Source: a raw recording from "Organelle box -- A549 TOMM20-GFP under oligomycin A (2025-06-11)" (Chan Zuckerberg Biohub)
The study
Live human A549 lung adenocarcinoma cells, GFP-tagged at the endogenous TOMM20, are given oligomycin A (0.5 or 5 µM), which blocks mitochondrial ATP synthase, or the vehicle DMSO. Imaging starts about 3 h or about 21 h after treatment, with nine fields per condition, one well each.

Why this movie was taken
It is one vehicle-control field (well 01, uninfected, DMSO 21 h before the first frame), for comparison with the drug-treated wells. Nobody chose it for what it shows. Top left: TOMM20-GFP (mitochondrial outer membrane). Top right: brightfield, one plane. Bottom left: nuclear stain. Bottom right: merge, GFP green and nuclear stain magenta. There are only 3 frames, at 21, 22 and 23 h after treatment, so cells can move, divide or detach unseen between them. Scale 0.349 µm per pixel. Spinning-disk confocal; GFP is a maximum projection that may not span the cells' whole depth. Fluorescence has fixed contrast and gamma 0.7, and the brightest parts can saturate. Bleaching, drift and focus are not corrected. Fields of one well may overlap and are not independent replicates.

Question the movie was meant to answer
How are mitochondria distributed and shaped in vehicle-treated cells, and do they, the nuclei or the cells change over these three time points?

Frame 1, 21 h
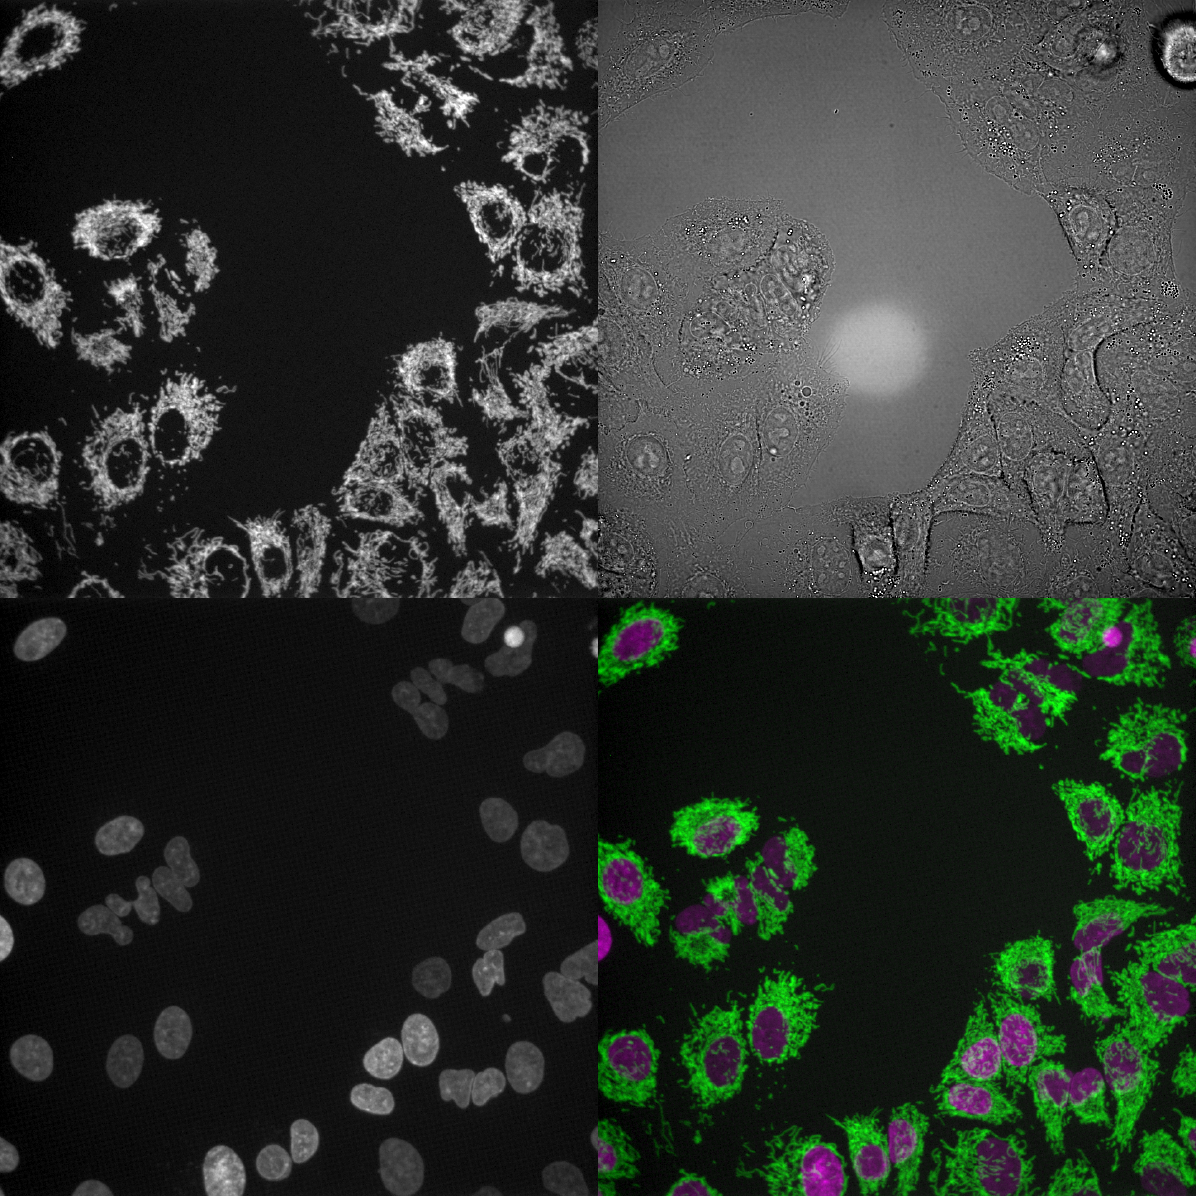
These A549 epithelial cells carry GFP on TOMM20, a receptor of the outer-membrane complex that imports nuclear-encoded proteins, so the signal outlines mitochondria but does not report membrane potential or ATP output. Mitochondria normally travel along microtubules and keep remodelling by fusion (mitofusins, OPA1) and DRP1-driven fission. Oligomycin blocks proton flow through ATP synthase, which stops oxidative ATP production and, in other work on fibroblasts, fragments the network within hours (PMC11089353). These cells received only DMSO, so they show the baseline.

At 21 h nearly all cells are spread and attached around an open, cell-free area; one at the upper right edge is rounded. Most hold a dense meshwork of short and longer tubules around the nucleus, thinning to separate rods and dots outward. Brightfield shows flat cytoplasm reaching well beyond the TOMM20 signal, so mitochondria concentrate in the thicker cell centre, probably gathered by microtubules; crossing tubules there cannot be told from fused ones in projection.

Most nuclei are smooth ovals, but two groups form chains of dim lobes. In the left chain the mitochondria already lie in four separate patches, so these are probably crowded cells, some with lobed nuclei. In the upper chain the mitochondria flank and thread between the lobes with no cell border visible among them, which fits one multinucleated or multilobed cell, perhaps from failed division. A compact, bright nuclear body near the upper right suggests condensed chromatin from a dying cell or debris. The vehicle population is therefore mostly healthy-looking but not uniform.

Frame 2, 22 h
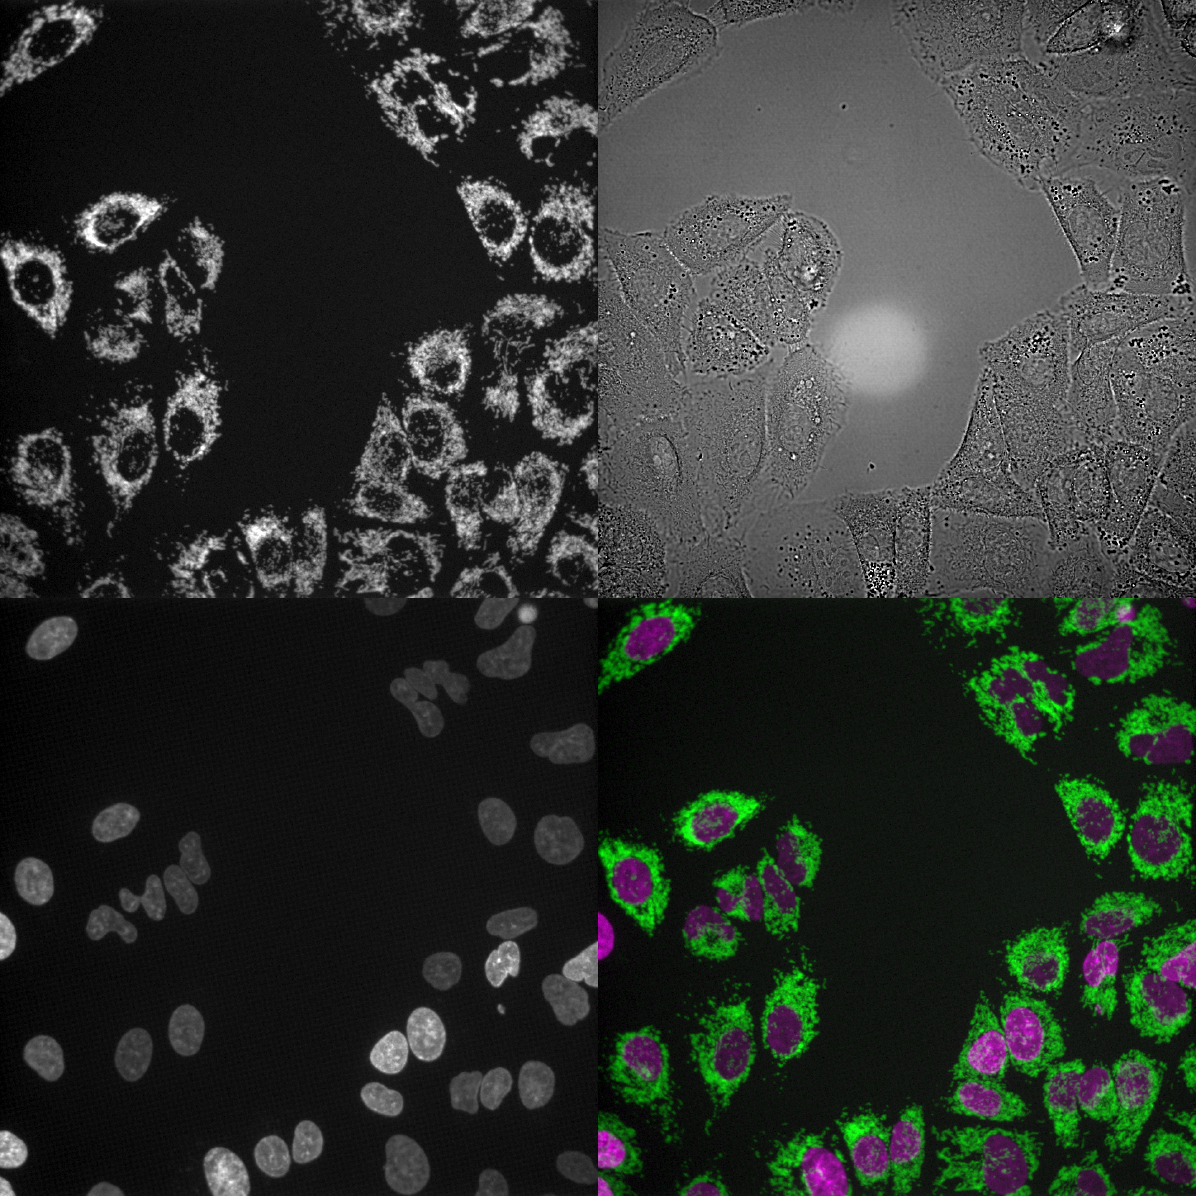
The mitochondrial network has broken up across much of the field within an hour, without drug. The long tubules that stretched outward and over nuclei at 21 h are now mostly short rods and dots, still clustered around each nucleus; pieces that can be resolved singly average about 2.4 µm, down from 2.8 µm, and those longer than 4 µm fall from about 22% to 13%. Brightfield focus has shifted, but blurring the 21 h image does not shorten its pieces this way, so real fragmentation is likely. A shift towards DRP1-driven fission over fusion would do this; illumination, temperature or medium stress is a plausible trigger, but none was measured. TOMM20 cannot show whether ATP production fell.

The cells are also beginning to pull apart. They stay attached around the open area and mostly spread, but narrow gaps have opened between neighbours that touched or overlapped at 21 h, among the left group and between the right-hand cells, and fine fibres bridge some of them. Loss of tension balance between neighbours, from stronger contraction or weaker junctions, would produce this, so the cell body and the mitochondria are changing within the same hour.

Most nuclei stay smooth ovals. Many look brighter, most strikingly on the right, yet their area is unchanged, so compaction alone does not explain it; continued dye uptake or focus probably does.

Cell borders now run between the mitochondrial patches of the left nuclear chain, confirming crowded neighbours. The upper chain still shares one mitochondrial territory, supporting a single multilobed or multinucleated cell.

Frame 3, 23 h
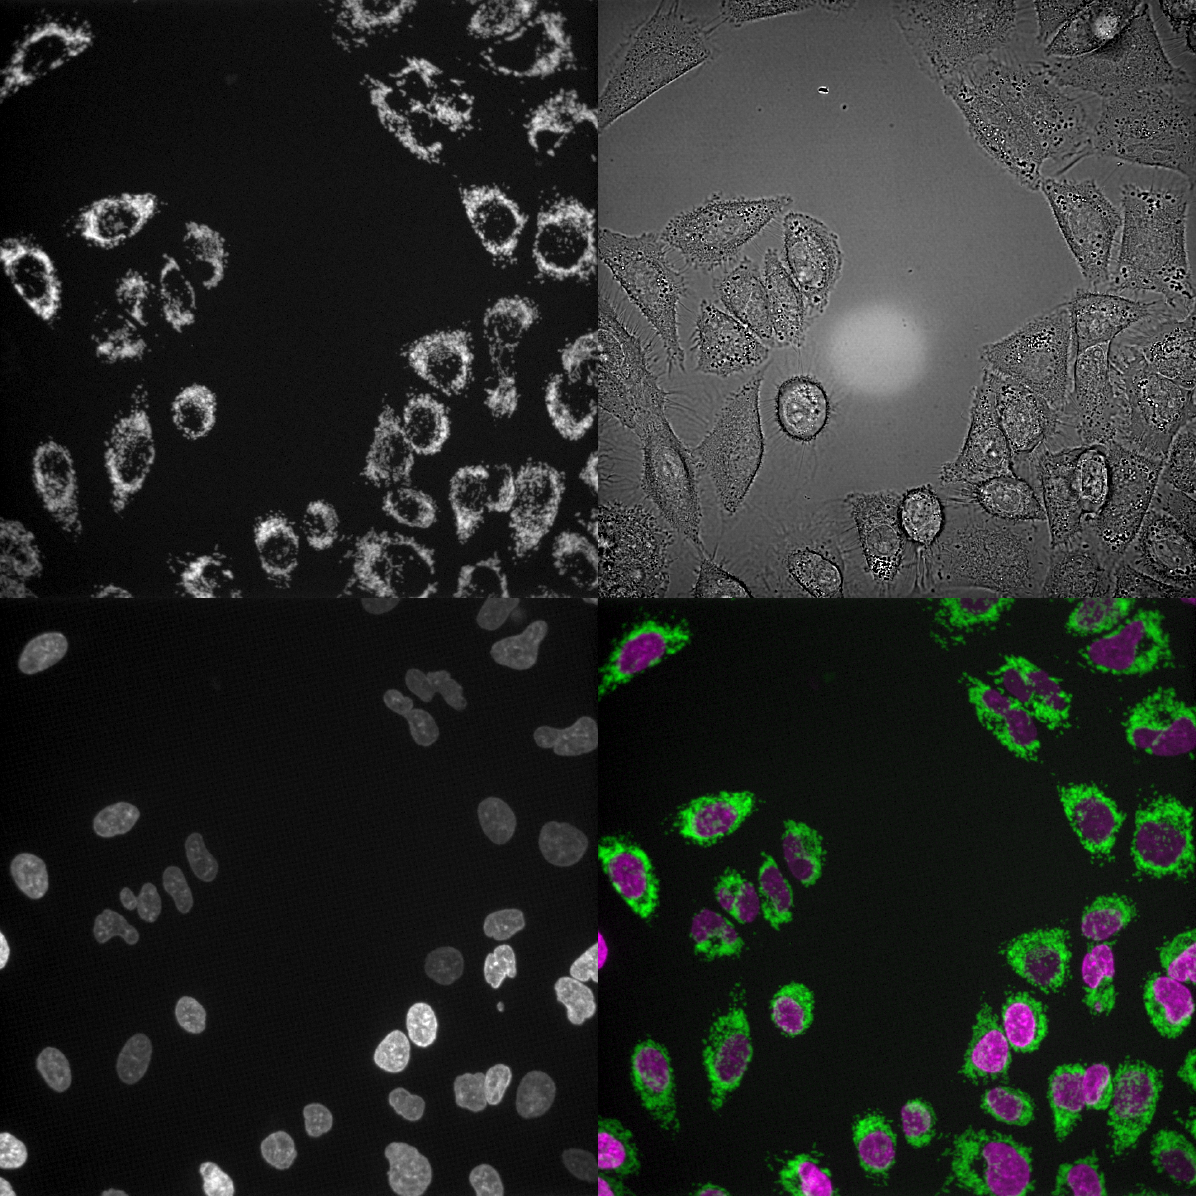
The pulling-in that began by 22 h is now strong: many cells have withdrawn their edges and lost contact with neighbours, so the fragmentation at 22 h looks like part of a wider stress response. Left of the gap, a spread cell has rounded up and others have narrowed into spindles, leaving thin retraction fibres where they were still anchored; cells along the lower edge and in the lower-right cluster also round. The upper-right cells stay flat, but fibre-crossed gaps about 10 µm wide now separate them. Actomyosin contraction, probably RhoA/ROCK-driven, combined with weakening adhesions would do this. The rounded cells' nuclei remain intact without mitotic condensation, arguing against mitotic rounding. Nuclei shrink in projection even in cells that have not rounded, by about 12% in typical cells since 21 h and by over 40% in the rounded cell left of the gap, probably because they are less flattened as the cells retract, though water loss is possible. No obvious blebbing or nuclear fragmentation points to apoptosis.

Mitochondria remain short rods and dots, drawn into smaller perinuclear territories with the shrinking cytoplasm. Total TOMM20 signal is about a third lower than at 21 h, but bleaching is uncorrected, so this is not evidence of mitochondrial loss. Light, cooling or medium evaporation could explain the changes, so these later frames are a questionable resting baseline.

The upper nuclear chain again shows mitochondria massed on two sides of its lobes, as at 21 h, but brightfield still shows one outline with no border between them, so a single multinucleated or multilobed cell remains likelier than two neighbours.

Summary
A549 mitochondria form a network whose shape depends on the balance of fusion and fission, and which microtubules usually gather around the nucleus. TOMM20-GFP outlines that network but does not report ATP production. At 21 h the spread cells held dense perinuclear meshworks with longer tubules reaching outward. By 22 h short rods and dots had replaced most long tubules across much of the field, while cells stayed mostly spread but had begun to part from their neighbours. A shift towards DRP1-driven fission probably did this; defocus alone does not reproduce it. By 23 h many cells, especially left of and below the gap, had retracted, leaving thin fibres, and a few had rounded, drawing their fragmented mitochondria closer to the nucleus. Actomyosin contraction with weakened adhesion is the likely mechanism. Nuclei of attached cells showed neither mitotic condensation nor obvious apoptotic fragmentation. Fields from another DMSO well imaged from 3 h and from both oligomycin doses at 21 h change in the same way between their first and third frames, so the response follows the start of imaging rather than time in DMSO or drug. Light is a plausible cause, since blue light shortens mitochondria through DRP1 in other cells (PMC6277708), but cooling or evaporation would fit too.

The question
The movie answers partly. At 21 h mitochondria are mostly tubular and perinuclear, the best baseline here. They become short and punctate by 22 h and remain so at 23 h, when their territories also shrink in contracting cells. Most nuclei keep smooth outlines; they brighten from 22 h without changing area, then lose about 12% of their projected area by 23 h, and much more where the cell rounds. No division is visible. Hourly frames cannot show individual fission events, and projection hides true connections. Two other fields of this well also lose connected network by 22 h, with little or no rounding, so mitochondrial change is common in this well but strong retraction is not. Because the control changes during imaging, drug effects are best judged from the first frames; there, one field of each oligomycin dose still has long tubules much like these.

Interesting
First, mitochondrial shortening and the first parting of neighbours appear in the same hour, and strong retraction comes after. Upper-right cells stay flat despite short mitochondria, and another field of this well has shortened mitochondria in cells that remain spread, so fragmentation does not force rounding. Which starts first is not resolved here, and causality is unknown. Imaging every minute with DRP1 or ROCK inhibition, plus unilluminated fields, would test it.

Second, retraction is uneven, strongest left of and below the gap, weaker in the upper right, and different between fields of the well. Adhesion strength, neighbour contact or local conditions could set this sensitivity. I am confident of the unevenness but not the cause; paxillin and E-cadherin imaging, with traction measurements, would help.

Third, several cells have lobed or paired nuclei, and a small DNA-stained body stays beside a lobed nucleus on the right in all three frames, possibly a micronucleus. Past chromosome missegregation or failed division could explain these. The shapes are clear, their origin is not; membrane and lamin staining, centromere FISH and longer lineage tracking would test it.

